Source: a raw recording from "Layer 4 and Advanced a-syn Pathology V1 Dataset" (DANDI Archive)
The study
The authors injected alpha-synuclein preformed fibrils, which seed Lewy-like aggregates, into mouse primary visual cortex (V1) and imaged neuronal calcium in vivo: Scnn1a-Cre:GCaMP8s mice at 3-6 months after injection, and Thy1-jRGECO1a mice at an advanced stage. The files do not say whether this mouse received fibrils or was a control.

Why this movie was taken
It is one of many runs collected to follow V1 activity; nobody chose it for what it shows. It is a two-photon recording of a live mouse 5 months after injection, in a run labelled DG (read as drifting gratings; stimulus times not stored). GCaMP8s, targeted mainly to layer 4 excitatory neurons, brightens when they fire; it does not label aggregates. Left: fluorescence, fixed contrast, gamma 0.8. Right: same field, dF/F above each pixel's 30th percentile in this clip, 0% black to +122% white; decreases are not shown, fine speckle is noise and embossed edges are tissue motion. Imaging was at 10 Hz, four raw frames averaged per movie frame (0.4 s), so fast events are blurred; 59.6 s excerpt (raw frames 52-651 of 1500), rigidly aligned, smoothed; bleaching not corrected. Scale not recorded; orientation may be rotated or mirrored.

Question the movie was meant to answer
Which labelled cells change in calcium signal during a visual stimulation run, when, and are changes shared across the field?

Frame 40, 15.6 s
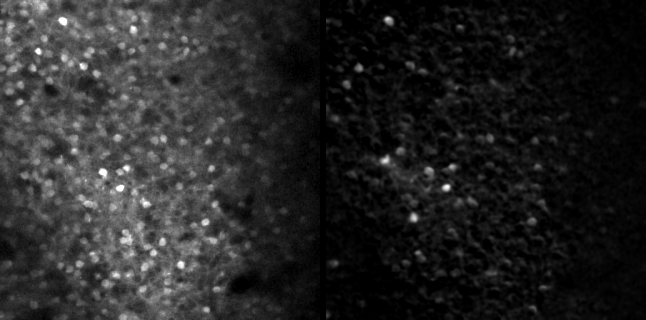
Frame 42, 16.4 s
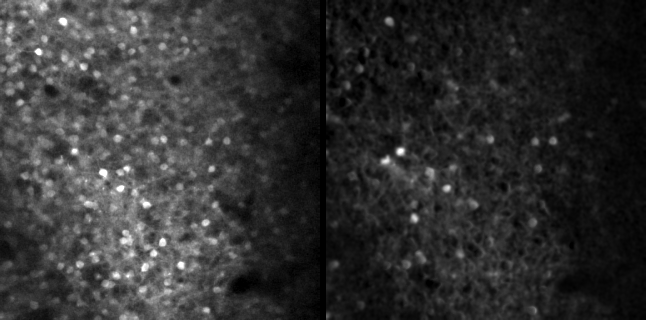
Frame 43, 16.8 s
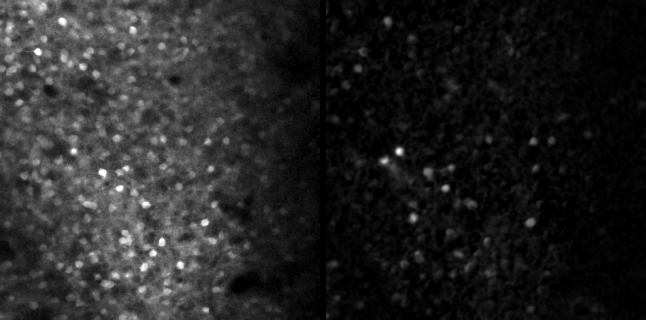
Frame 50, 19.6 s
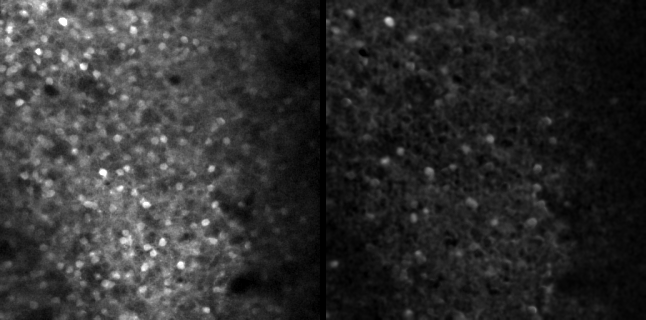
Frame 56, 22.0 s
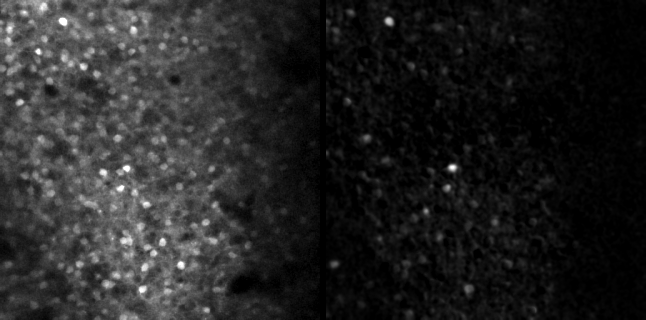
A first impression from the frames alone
Single layer 4 neurons stay active for about 8 s, across two of the shared 4 s cycles. Seen: each neuron stays bright through at least two field-wide lows (near 10.4 and 14.0 s, 38.4 and 42.4 s, 54.8 and 58.0 s), dimming only partly, while most others come and go. Known: GCaMP8s normally decays well within this time, so repeated firing is likely. Inference: if the 4 s rhythm is one grating per cycle, a tuned layer 4 cell should not bridge two different gratings. These cells may be broadly tuned, locked to a slower stimulus block, sustained by recurrent input, spontaneously active, or slow to clear calcium. Three similar bouts in different cells make this more than one odd cell.

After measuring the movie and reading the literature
Visual cortex cells bright for many seconds
Two of the three named nerve cells in a mouse's visual cortex stay bright for about 6 to 9 seconds while the third flickers with a shared 4-second rhythm, and bouts of 8 seconds or more also occur in every other recording opened, including two without a stimulation run.

Two tests that the claim needs cannot be run: stimulus times and injection status are not stored, so whether a cell bridges two gratings, or whether fibrils matter, is untested. One test that could be run went partly against it.

The first reader's three cells are real and separate. Their steadiness is partly a display effect: 76-93% of soma pixels are clipped at peak. On pixels that never approach the ceiling, A stays above half-maximum for 8.0 s and B for 6.0 s (9.2 and 8.8 s at one third), whereas the tapered cell C breaks into 2.4 s pieces that lose about two-thirds of their signal at the field lows. The claim of about 8 s across two cycles therefore holds for A, roughly for B, and fails for C. C instead responds on successive cycles, having started at 47.2 s.

In the whole field 9 of 94 active cells have a bout of at least 8 s, or 3 of 58 when any clipped cell is excluded, and the count depends on the threshold (28 to 2 of 94).

Slow clearing after one burst is unlikely for A and B, which rise again after troughs and elsewhere decay with constants of 0.5-0.8 s. But only 3 of 11 long bouts here, and 30 of 63 over six movies, pass a strict test for two or more peaks. Repeated firing is thus the best reading for the named cells, not shown for all long bouts.

The 4 s rhythm is real and proportional to tissue brightness. It is clear in both grating runs of this mouse and not in its spontaneous run, nor clearly in the two other mice's grating runs. That fits a stimulus without proving one.

Long bouts are not special to this run. They appear in five of five other movies: 26 of 151 active cells in two spontaneous runs and 32 of 322 in four grating runs, this one included. Runs differ in month, field, contrast and motion, and cells are not independent, so I claim presence, not a difference.

No source paper was found. The nearest opened work, PMC7973048, reports V1 activity outlasting a visual cue. What remains is a description of seconds-long bouts in layer 4-targeted cells, cause untested. The finding is ordinary: low interest.

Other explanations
1. One burst then slow calcium clearing: about 10% for A and B; rejected for C. For: median fall from 80% to 40% of maximum 2.0 s; few bouts pass the strict multi-peak test. Against: re-rises after troughs on unclipped pixels; decay constants of about 0.5-0.8 s elsewhere in the same cells, mostly on smaller events; repeated inputs on deconvolution at 0.5-2 s. Slow clearing may lengthen tails.
2. Responses to successive gratings: about 45% as a contributor, strongest for C, which breaks up at the field lows. Against as a sole cause: A's trough at 12.8 s is off the field low, and no stimulus times exist.
3. A stimulus block of 8 s or more: about 10%. Similar irregular blocks occur in spontaneous runs.
4. Fibril-related hyperactivity: about 5%, untestable; injection status is not stored.
5. Display: clipping made the flat tops and inflated durations (shown), but not the bouts in A and B. Four-frame averaging (0.4 s) hides fast firing but cannot create 6-9 s bouts. The 59.6 s excerpt cuts C's bouts at both ends. Screen light unlikely.
Rivals overlap.

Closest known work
Nearest opened: PMC7973048 (passages opened): activity outlasting a visual cue in mouse V1, including sustained increases, without reward. Same: prolonged V1 activity. Differs: conditioning design with known cues; layer 4 not identified in what was read. What is left as new: only a description of long bouts in Scnn1a-targeted cells with GCaMP8s; no new mechanism.
PMC8643497 (passages opened): fibril-seeded mice show raised spontaneous activity and synchrony in layer 2/3 of somatosensory cortex. Differs in area, layer and injection site; not bout length.
PMC10060165 (passages opened): jGCaMP8 sensors with gratings in V1; half-decay after the stimulus is plotted for 655 jGCaMP8s cells, but I did not obtain the value.
PMC6971207 (passages opened): layer 4 V1 calcium imaging; does not address such bouts in what was read.
PMC8376248 (not opened, abstract only): stable spontaneous and evoked ensembles in layer 2/3 of mouse visual cortex.

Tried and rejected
Flat tops at face value: clipped; unclipped pixels shorten A and B and break C. A regular spacing of internal peaks near 2 s, suggested by a loose peak test: dropped, because only 30 of 63 long bouts have two or more peaks on the strict test. 'Spontaneous exceeds DG' as a result: not claimed; the same-mouse difference (21/101 against 9/94, P=0.046) is borderline, treats cells as independent, and shrinks to 5/60 against 3/58 in unclipped cells. Screen light: rejected. A misplaced vessel box in a check is not used. Common 4 s phase across DG movies: not found. Rise-locking at 4 s is not specific, since a spontaneous run also exceeds its null (1087, R=0.103 against 0.041) and DG 1001 does not (0.061 against 0.063). Not runnable: stimulus alignment, 10 Hz traces over all 1500 frames, fibril against control.

